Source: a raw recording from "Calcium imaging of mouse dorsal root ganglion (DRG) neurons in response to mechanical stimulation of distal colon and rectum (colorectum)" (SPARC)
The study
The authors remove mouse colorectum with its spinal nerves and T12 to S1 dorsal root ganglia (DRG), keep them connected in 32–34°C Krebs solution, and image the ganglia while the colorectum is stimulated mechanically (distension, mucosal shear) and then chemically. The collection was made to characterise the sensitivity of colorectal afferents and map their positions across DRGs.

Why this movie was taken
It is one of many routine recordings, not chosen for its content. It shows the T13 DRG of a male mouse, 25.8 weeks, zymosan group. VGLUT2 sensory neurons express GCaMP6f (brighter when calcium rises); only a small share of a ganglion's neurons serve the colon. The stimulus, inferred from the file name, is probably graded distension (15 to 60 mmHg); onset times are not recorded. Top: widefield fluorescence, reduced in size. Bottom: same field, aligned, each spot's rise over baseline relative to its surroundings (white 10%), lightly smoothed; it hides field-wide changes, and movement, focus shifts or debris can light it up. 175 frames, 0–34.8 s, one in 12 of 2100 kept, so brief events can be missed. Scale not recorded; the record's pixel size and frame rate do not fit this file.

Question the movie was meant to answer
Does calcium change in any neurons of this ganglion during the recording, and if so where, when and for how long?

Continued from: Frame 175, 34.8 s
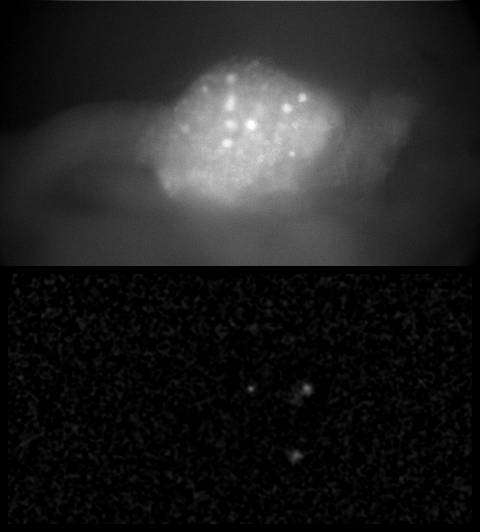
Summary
Sensory neurons in the T13 ganglion carry spikes from peripheral endings to the spinal cord. Spikes reaching the soma open calcium channels, and GCaMP6f brightens until pumps, exchangers and buffers clear the calcium. Most of the ganglion stayed at baseline, including most of its brightest somata.

Activity was sparse and staggered. At 0 s calcium was already raised in three places: a lower-half neuron, which recovered by about 6 s; an upper-edge source, which stayed high until about 6 s and faded by 14.8 s; and a stump-facing source, which rose again at about 3 and 6.6 s and faded by about 9 s. After a quieter interval, a neuron just below the brightest central soma fired in bouts from 15.2 to about 30 s. The brightest soma rose from about 16 s and stayed raised, with dips, to the end. A third central cell rose briefly at about 0.8, 8.8, 26.2 and 30.4 s. A blurred lower-margin source rose from about 20 s and persisted. Near the stump, a diffuse patch was raised from about 22 to 29 s, and a compact core climbed from about 33.8 s. These cells probably show tapering, bursting, occasional and sustained firing.

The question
Yes: calcium probably changes in about nine places. The best supported are the lower-half neuron (0–6 s), the upper-edge source (0–14.8 s), the brightest central soma (16–34.8 s), the neuron below it (weakly near 8.3 s, then bouts peaking near 16.6, 19.5, 23.1, 25.2, 28.2 and 29.6 s), the cell on the bright soma's stump side (four brief events) and the lower-margin source (20–34.8 s). Near the stump, the early source (0–9 s), the patch (22–29 s) and the late core (33.8–34.8 s) lie about one to two soma widths apart and are probably different deep neurons. An extension above the lower-margin source (near 18.8 and 28.6–32 s) and a diffuse signal inside the late core are tentative. Frames at 0.0, 8.8, 18.4, 29.6 and 34.8 s show the main sources. Several of these places also rise and recover in other recordings of this ganglion, which favours neurons over debris or focus change. Some starts and ends lie outside the recording, and brief events may be missed. Without stimulus times, no change can be assigned to distension or the colon; in mouse tracing, T13–L1 ganglia hold far fewer distal-colon neurons than L6 (PMC11263295).

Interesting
1. Three neighbouring neurons fired in different patterns: one stayed raised, one burst roughly every 1.5–3.5 s, and one rose briefly only four times. The first two began within about a second of each other, but later bouts in one did not reliably match rises in the other. Chance proximity may suffice. Coupling is possible, since colonic inflammation of another kind increased coupling among satellite glia in mouse ganglia (PMC4602093). Confidence is high for the different time courses and low for coupling. Full-rate imaging with gap-junction or purinergic blockers, before and after cutting the nerve, would test it.

2. The lower-half and upper-edge sources recovered smoothly, with time constants of about 2.4 and 3 s. In another distension recording the upper-edge spot recovered in about 1 s after a shorter rise, so clearance may slow with calcium load, through mitochondrial buffering for example, or firing may have tapered here. Confidence is moderate for the slow decline and low for mechanism; the time base is also uncertain, because the record's frame rate does not fit this file. Axon recording with focal-plane tracking, then blocking mitochondrial uptake, would separate these.

3. Stump-facing activity came from at least three neighbouring positions in turn, not one recurring source. In another distension recording, overlapping positions there rise together. They could be a cluster of deep neurons sharing an input. Confidence is moderate for separate sources and low for shared input; volumetric imaging with timed distension and retrograde colonic labelling would test it.

